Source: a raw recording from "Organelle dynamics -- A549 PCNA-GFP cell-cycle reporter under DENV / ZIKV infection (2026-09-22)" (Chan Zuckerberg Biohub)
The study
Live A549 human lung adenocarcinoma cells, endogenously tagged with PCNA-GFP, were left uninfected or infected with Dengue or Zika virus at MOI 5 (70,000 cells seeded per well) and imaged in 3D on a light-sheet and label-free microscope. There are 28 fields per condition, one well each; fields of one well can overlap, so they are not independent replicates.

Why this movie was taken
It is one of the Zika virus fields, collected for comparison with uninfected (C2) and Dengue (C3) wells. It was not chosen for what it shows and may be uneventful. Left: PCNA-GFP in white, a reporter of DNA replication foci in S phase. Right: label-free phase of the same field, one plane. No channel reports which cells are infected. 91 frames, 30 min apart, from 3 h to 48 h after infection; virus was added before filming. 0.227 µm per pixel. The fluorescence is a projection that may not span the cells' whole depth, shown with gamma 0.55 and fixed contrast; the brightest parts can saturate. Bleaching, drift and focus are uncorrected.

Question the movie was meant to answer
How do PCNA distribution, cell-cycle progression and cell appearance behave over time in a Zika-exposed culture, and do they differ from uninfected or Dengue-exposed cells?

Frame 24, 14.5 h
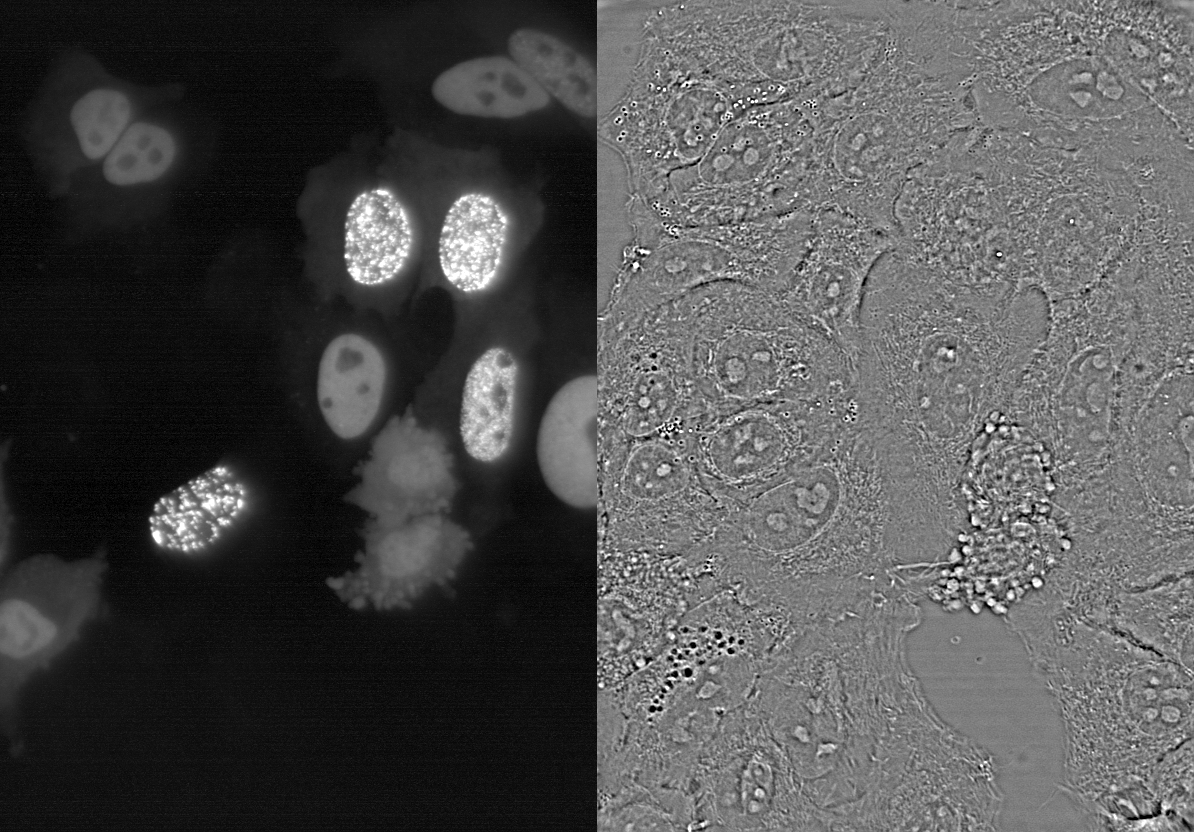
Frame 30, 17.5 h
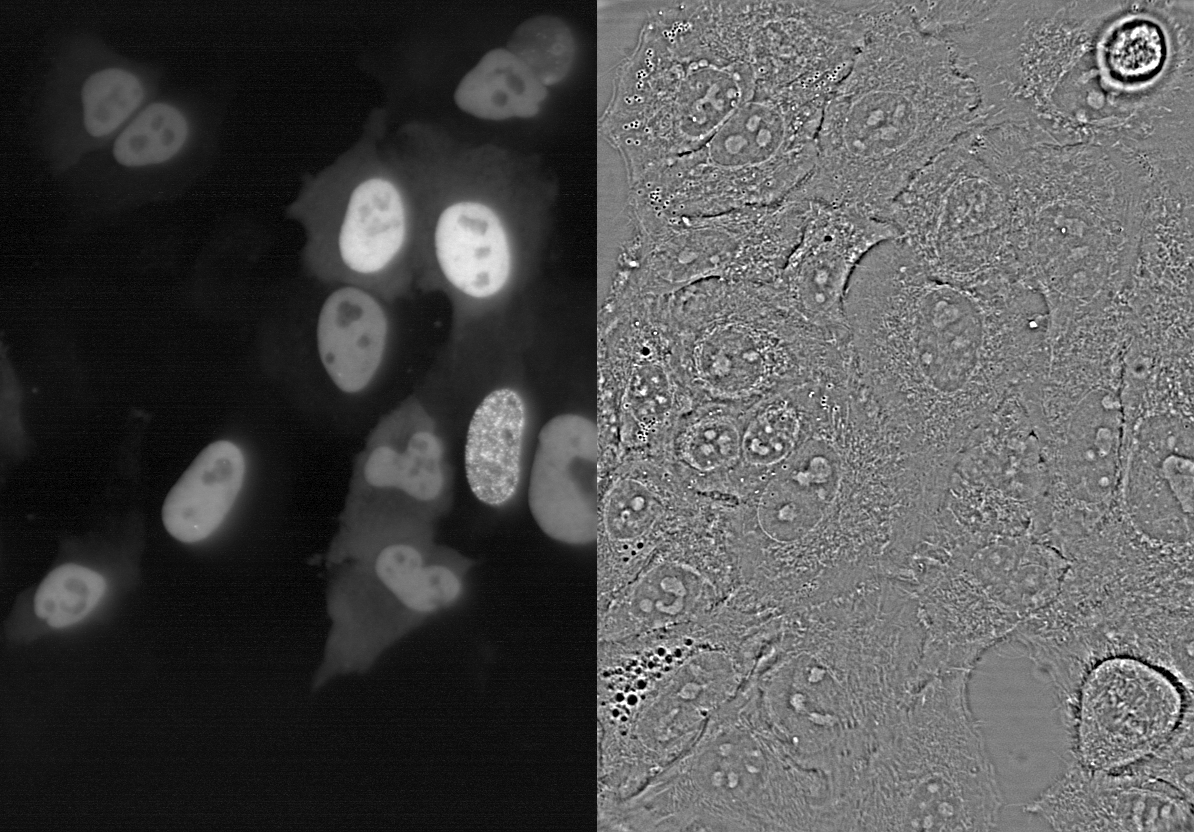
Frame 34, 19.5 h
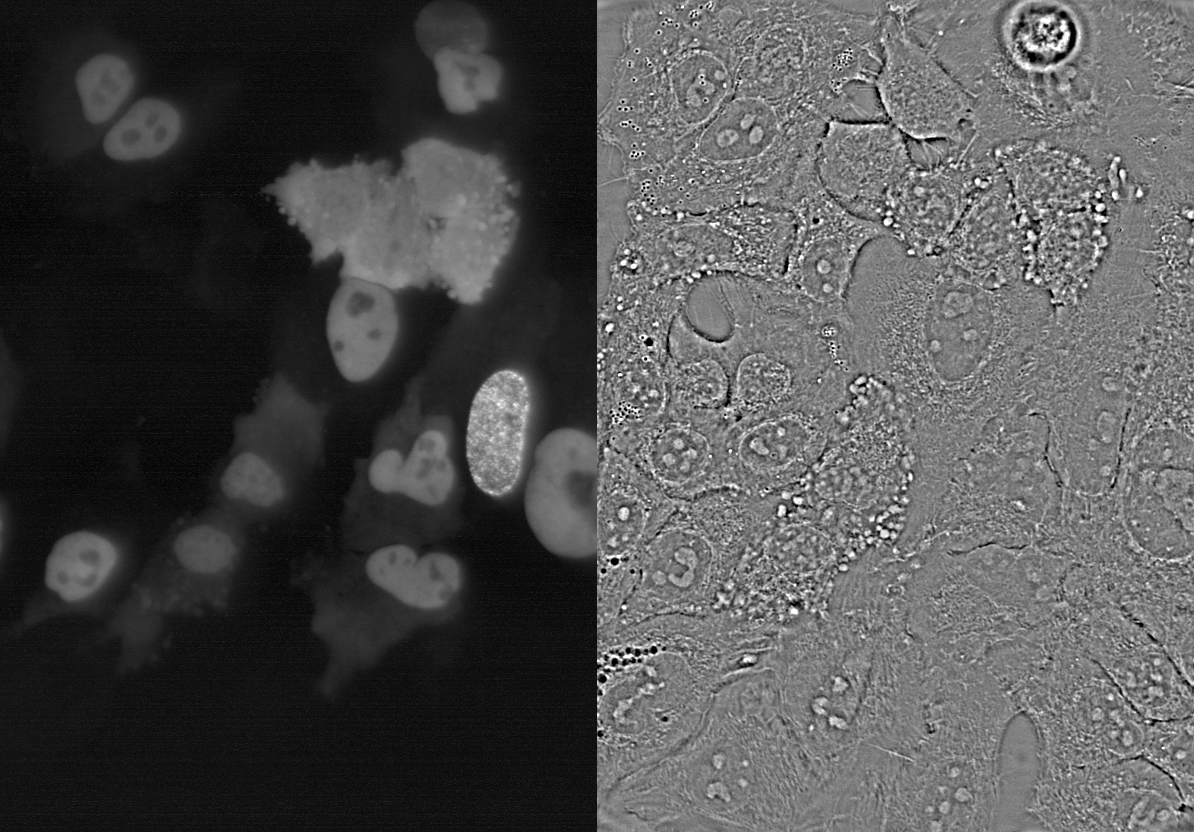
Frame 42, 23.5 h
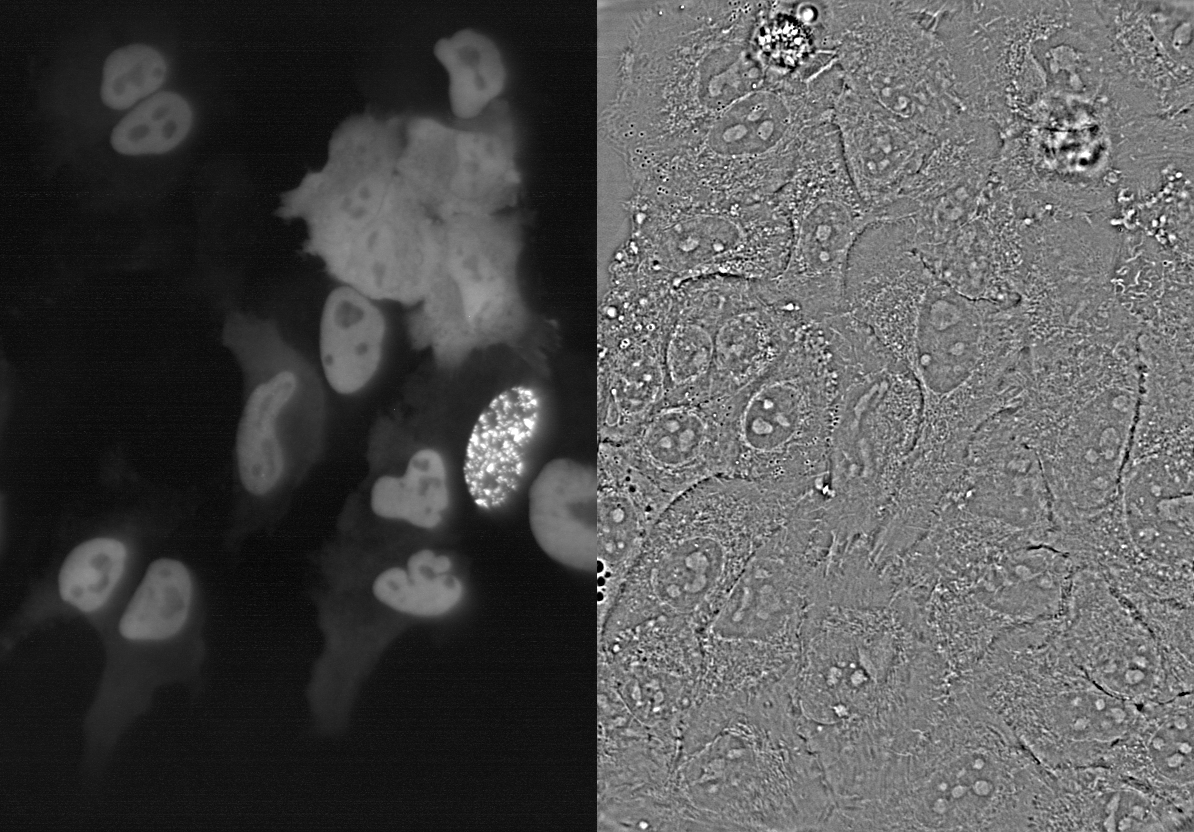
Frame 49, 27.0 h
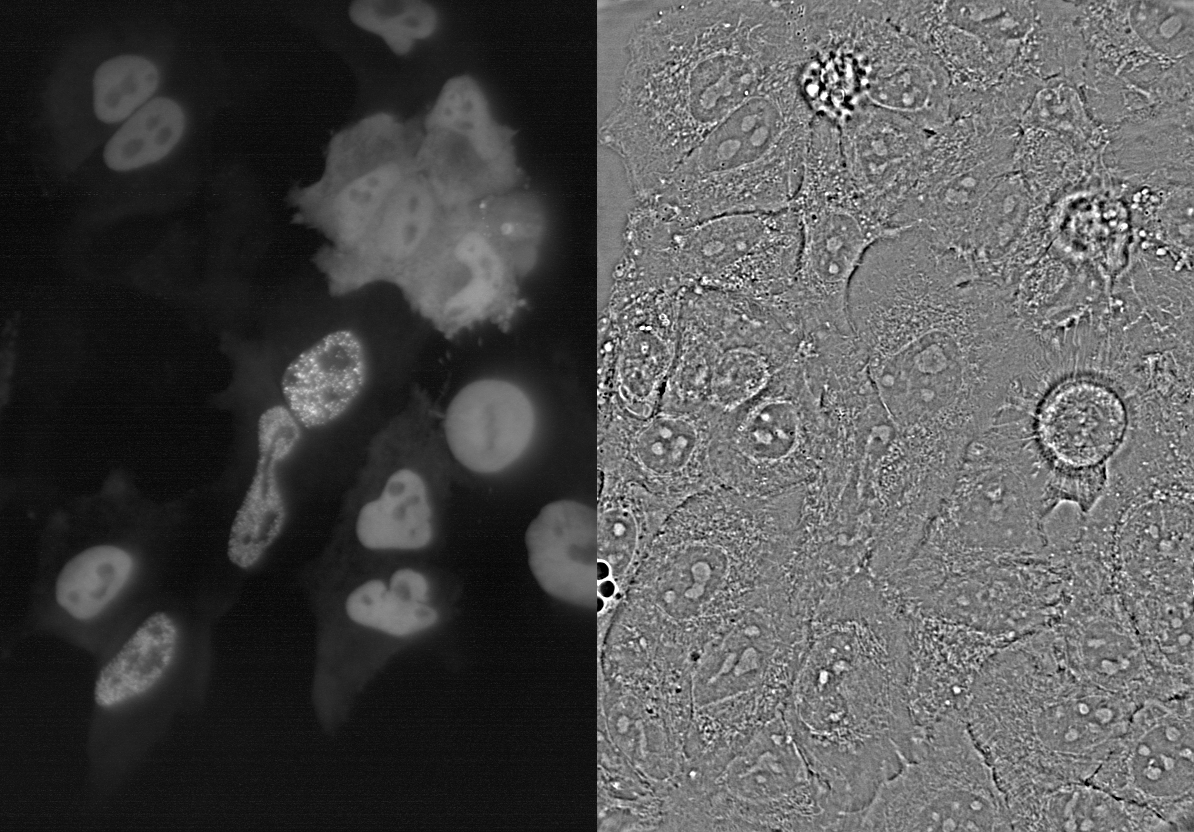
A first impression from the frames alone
A mother with lingering PCNA spots and a longer G2 produced two daughters that both failed in S and died. The lower-left mother lost nearly all foci between 14.5 and 15.5 h but kept a few small PCNA spots at 17 and 17.5 h, and divided about 3.5 h after the bulk of foci dispersed, against about 1.5-2 h for the bright pair. Both daughters entered S early (about 5 and 6.5 h after birth), both lost foci without late clusters, and both died, near 34.5 and 41 h. One reading is that the spots were unfinished replication or repair, that mitosis went ahead anyway, and that damage was inherited by both daughters. This would place the first fault one generation before the visible failure. The short G1 is unexpected, because inherited replication stress usually favours a longer, p21-high G1. Shared infection of the family is an equally plausible cause. The central nucleus also kept late spots and has not divided, so spots alone do not predict the outcome.

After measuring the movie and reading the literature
Lingering PCNA spot vanished before division; daughters died
In a Zika-exposed culture one cell kept a single tiny replication-protein spot for about two hours after most DNA copying ended, lost sight of it before dividing, and both its daughters later died; whether the mother passed on DNA damage was not tested.

What could not be tested comes first: no channel reports DNA damage or infection, and all lineages in the archive were not scored. The cause of the daughters' deaths is therefore open.

What is seen is one lineage. The lower-left mother replicates in coarse late-S clusters until 14.5 h, is nearly clear by 15.5 h, and carries one tiny PCNA spot at a fixed place until 17.5 h, 13 to 25 times above local noise. The spot is undetectable at 18.0 h and 18.5 h, and the division figure appears at 19.0 h. Mitosis over a persisting spot is thus not seen. Both daughters begin S about 5 and 6.5 h after birth, fade without late clusters, and die with blebbing at 34.5 and 41 h, in fluorescence and phase.

Is the mother unusual? Her G2 of 3.5 h exceeds the 1.5-2 h of five neighbours. Uninfected cells reached this length in 1 of 12 divisions, so she is at the long end but not outside. That uninfected cell's daughters both entered S, and a Zika-exposed cell with a 4 h G2 had two daughters alive at f60. The early S is uncommon: 1 of 5 uninfected daughters with known timing matched it.

The evidence against my reading should be plain. Across 35 S-exit events, spots above 0.3 contrast at an hour or later occurred in 4 of 16 Zika events, 0 of 16 uninfected and 0 of 3 Dengue. Of those four cells two were seen to divide, and all four daughters appear to have died, against at least 3 of 11 daughters of spot-free Zika mothers. This favours a link between spots and death. But it is two mothers, scored unblinded with a threshold set afterwards; weaker specks occur in uninfected cells; and in the second case the daughters died without visible S, a different failure.

The pictures are projections that may not span the nucleus and are displayed with gamma. Projection cannot easily create a spot that stays in place in five frames, but it could hide one, so the disappearance at 18.0 h, and absences elsewhere, could partly be depth effects.

My preferred account, at about 55%, is a slow S exit plus a shared infection or cell state in the sisters; inherited damage gets about 15%. The nearest paper I opened, PMC9226383, already shows DNA synthesis persisting through G2 after mild replication stress. What would be new is only the link with daughter death in Zika-exposed cells, and that remains unproven.

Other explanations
1. Unfinished replication or repair in the mother with damage passed to both daughters (first reader). About 15%. For: 4 of 4 daughters of 2 spot-bearing mothers appear dead; PMC9226383 shows synthesis persisting in G2 under mild stress. Against: no spot seen in the last two frames before mitosis, so mitosis over a persisting site is not seen (damage without PCNA is not excluded); short rather than delayed G1. Damage untested.
2. Exposure-linked slowing of late S/G2 in some cells, independent of daughter death. About 20%. For: spots above 0.3 at 1 h or later in 4 of 16 Zika S exits (main_10, main_5, other2_13, other4_1), 0 of 16 uninfected, 0 of 3 Dengue. Against: Fisher two-sided about 0.10 by hand, threshold chosen after looking, one well per condition; at a 0.2 threshold uninfected other6_2 (3 late frames) and other7_15 (1 late frame) also count; uninfected other7_15 stayed undivided more than 10 h after S.
3. Constriction injury of the furrowed daughter, sister's death unrelated. About 5%. The furrow is real, but the unfurrowed sister died first.
4. Imaging artefact, under 5%: very unlikely for the spot; possible for its disappearance if it left the projected depth.

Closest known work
Nearest opened: PMC9226383 (passages read). U2OS cells under mild aphidicolin stress keep making DNA through G2 and into mitosis, shown with EdU in tracked mothers and G1 daughters. Same: late synthesis sites in G2, mother-daughter tracking. Differs: EdU and drug stress, no virus, no daughter death. Left as new: only the unproven association of lingering PCNA spots and daughter death in a Zika-exposed culture.
Abstract openings only, not opened: PMC9093132 (reading attempted, call limit reached): Zika drives mitotic catastrophe in neural progenitors by mitotic entry with DNA damage; other cell type, no PCNA-spot lineage in the abstract. PMC6299096: sister colon cancer cells share fates under cisplatin; drug, not virus. PMC4956615: PCNA retained into G2/M causes instability in elg1 yeast. PMC6322364: TIAR granules in late G2 under replication stress; other marker.

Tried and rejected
First segmentation script gave no output and was rewritten at half resolution. Automatic S-exit calls that were early-S fading or edge/segmentation errors (for example main_18, other6_7 f55, other2_3, other4_0) were dropped by eye. For other2_13 the spot sits on the nuclear rim: the eroded mask of a check catches it in only one late frame, so I relied on a check (0.58, 0.49) and images; without that choice the Zika count would be 3 or 4 depending on mask. Long G2 or short G1 as sufficient markers of doomed daughters was rejected (other6_2, other4_2; the fate of the other7_1 daughter was not followed). Death counts are by eye, unblinded, with unequal follow-up. One paper reading and two searches failed at the call limit, so the literature check is incomplete.

